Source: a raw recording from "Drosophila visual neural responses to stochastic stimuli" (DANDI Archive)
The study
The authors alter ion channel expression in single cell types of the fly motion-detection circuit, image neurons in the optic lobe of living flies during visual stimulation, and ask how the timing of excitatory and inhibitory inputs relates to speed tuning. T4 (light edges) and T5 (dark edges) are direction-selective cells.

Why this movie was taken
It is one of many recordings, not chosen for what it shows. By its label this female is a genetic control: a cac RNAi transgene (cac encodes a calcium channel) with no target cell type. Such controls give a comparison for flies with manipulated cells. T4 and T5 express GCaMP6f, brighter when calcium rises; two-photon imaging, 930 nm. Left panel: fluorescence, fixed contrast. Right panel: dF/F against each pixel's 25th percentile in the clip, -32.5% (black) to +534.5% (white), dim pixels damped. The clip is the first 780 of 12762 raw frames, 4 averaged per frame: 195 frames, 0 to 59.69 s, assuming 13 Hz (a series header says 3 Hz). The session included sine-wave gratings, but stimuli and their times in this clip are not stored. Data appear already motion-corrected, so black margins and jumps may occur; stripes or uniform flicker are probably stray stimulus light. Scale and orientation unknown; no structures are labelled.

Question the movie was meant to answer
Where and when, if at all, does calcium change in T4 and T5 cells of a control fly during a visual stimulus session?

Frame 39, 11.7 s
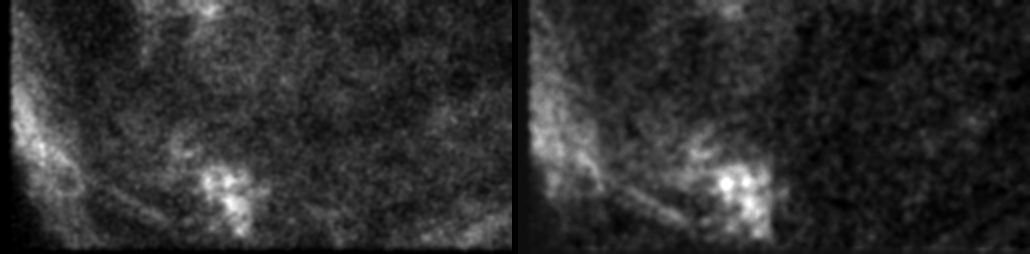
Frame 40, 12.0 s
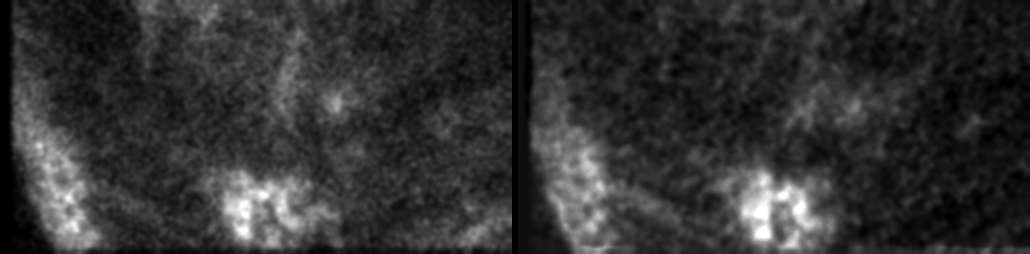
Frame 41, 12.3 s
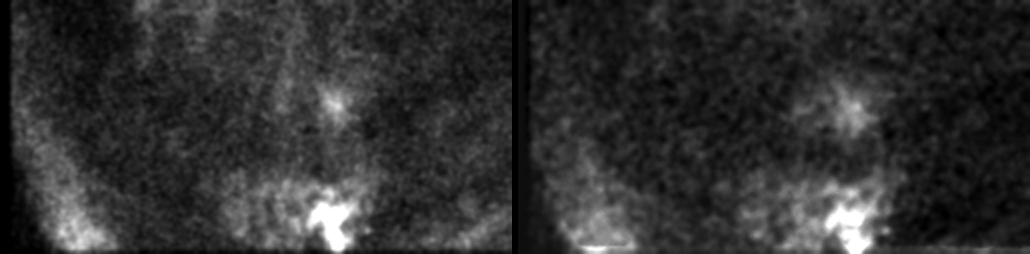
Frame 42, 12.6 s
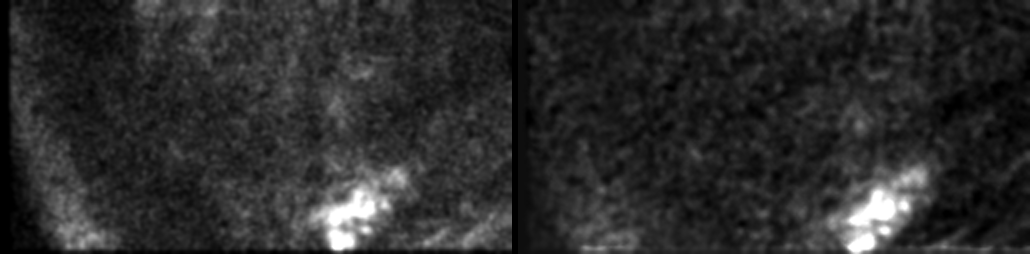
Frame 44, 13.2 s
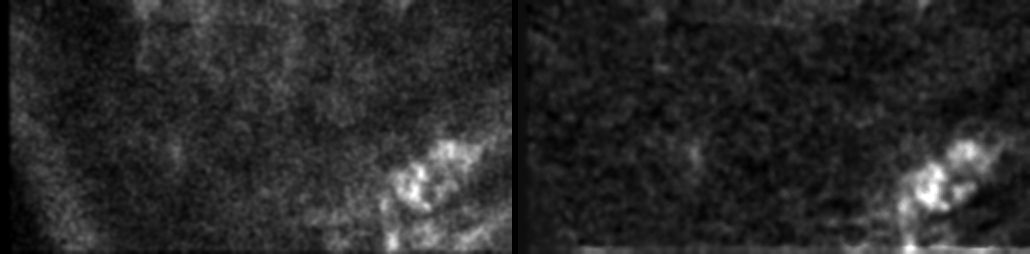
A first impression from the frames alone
The band joins only two of the four waves, and reverses its order between them. The frames show the band strongly raised with the waves at 11.7-12.3 s and 34.2-35.4 s. Its active stretch moves toward the edge-of-field end in the first and away from it in the second. It is almost silent during the waves at 23.4-25.8 and 45.2-47.7 s, although the neuropil clusters respond in both directions. By the earlier notes, background light rises around the band-positive waves and falls around the others. It is known that T4 prefers light edges and T5 dark edges, and that both project to the lobula plate. The inference is that the band holds T4 dendrites (medulla), with mixed T4 and T5 terminals in the neuropil. Thin neurites joining band and cluster appear in the band-positive waves, which fits. If so, T4 and T5 can be separated in a mixed recording without polarity labels.

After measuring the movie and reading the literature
Side band answers light edges, both directions
In flies whose light-edge and dark-edge motion cells both carry a calcium sensor, one side band of tissue responds far more when the scene brightens than when it darkens, whichever way the activity sweeps, as expected for the input branches of the light-edge cells; this layout is already known.

Not tested, and needed for the names: a T4-only or T5-only fly, the stimulus log, and the rest of the recording. None was available.

T4 cells report moving light edges and T5 cells moving dark edges. Both end in the lobula plate, but their input branches lie apart: T4 in the innermost medulla layer, T5 in the lobula (PMC5582866). The first reader proposed that a curved side band is the T4 input layer because it joins only two of four waves.

The observation holds. In the main movie the band rises by 1.67 and 1.91 in the two brightening waves and by 0.22 and 0.02 in the two darkening ones, while the neuropil answers all four. Outside light rises and falls as claimed. Moving the region or subtracting background keeps the band's index at 0.79 to 0.87. Across the four movies with a usable band, all 8 brightening responses exceed the darkening responses of the same movie.

The reversal is real in this movie: activity runs down the band in wave 1 and up it in wave 3. Its cause is plain. Times of the two opposite sweeps add to 153.7 in the band and 153.8 in the neuropil, as when one path is swept both ways. The band answers both directions, whereas the active depth in the neuropil changes with direction in 8 of 8 and 7 of 8 bins. That fits intermingled T4 dendrites and direction-layered terminals, an inference.

Some measurements narrow the reading. The band is not silent in wave 2: after dark-tissue background subtraction it rises 0.29, above a sham maximum of 0.10. In the other flies the preference is partial, and falls to 0.38 and 0.33 in two of them after subtraction; in 2669 one darkening response exceeds its sham maximum. Clear reversal appears in only one of those three. Sham windows in 2201 and 2236 reach 0.81 and 1.15. A thin neurite also lights in a dark wave. So the band prefers brightening; it does not exclude darkening, and separating T4 from T5 cleanly is shown only in the main movie, and there by polarity rather than by labels.

Averaging four frames blurs the two-frame sweep but cannot create the preference. With one pair per polarity in the excerpt, repetition in this fly is untested.

None of this is new. PMC10673857 imaged T4 dendrites in the medulla and T5 dendrites in the lobula from a shared driver because the cells 'can be unambiguously identified' there, and found the same preferences. PMC8769539 used edges to identify the terminals. The source paper could not be opened and the record does not mention the band. The finding is real and ordinary: useful for labelling this recording, not a discovery.

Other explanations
1) Stray light adds to the band. Against: small, sustained, and the index survives subtraction (0.79-0.84 in main); it does lower the index in 2201 (0.59 to 0.38) and 2236 (0.48 to 0.33). About 1% as sole cause.
2) Tissue movement or focus. Against: shifts mostly under 0.6 px and an ordered sweep. About 1%; a contributor in 2236.
3) Another T4-rich compartment (neurites, somata, part of the lobula plate). For: no landmarks are labelled. Against: separated by a dark gap and answers both directions. About 6%.
4) Band is not T4-specific but T5 parts there are dim or out of plane. For: residual darkening responses. Against: T5-like OFF responses are visible elsewhere in the neuropil. About 4%.

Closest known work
PMC10673857 (opened; passages only), the nearest: imaged T4 dendrites in the medulla and T5 dendrites in the lobula, 'locations where the cells can be unambiguously identified from a shared driver line'; T4 regions preferred ON and T5 regions OFF. Same: the separation and the polarity. Differs: red indicator, colour stimuli, selected regions rather than a wave across band and terminals in one field. Left as new: nothing biological; only the use of opposite sweeps to put dendrites and terminals on one time axis without a log.
PMC5582866 (opened; passages): T4 dendrites in the most proximal medulla layer, T5 in the lobula, four direction layers in the lobula plate.
PMC8769539 (opened; passages): ON and OFF edges used to identify T4 and T5 terminals.
PMC5047565 (opened; passages): T4/T5 terminals in four layers.
PMC6797552 (abstract only): second optic chiasm inverts the anteroposterior axis between medulla and lobula.

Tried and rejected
Tested and found insufficient: stray light, shift, saturation, repeated frames, sham windows and region placement. One background subtraction for the main movie gave no value for wave 3 because dark pixels were dropped; rerun in a check. Corner band in 2226 too noisy. Mirror case: one upper patch answers one of two darkening waves (wave 4 +1.59, wave 2 +0.26), so T5 dendrites are not shown.
Averaging and excerpting: the 4-frame averages blur timing to about 0.31 s and smear the 2-frame band sweep but cannot create a brightening preference or opposite orders. The 25th-percentile baseline scales all four waves alike. The excerpt holds one pair of each polarity, so repetition within the fly is untested. Single-plane imaging leaves the band's identity open.

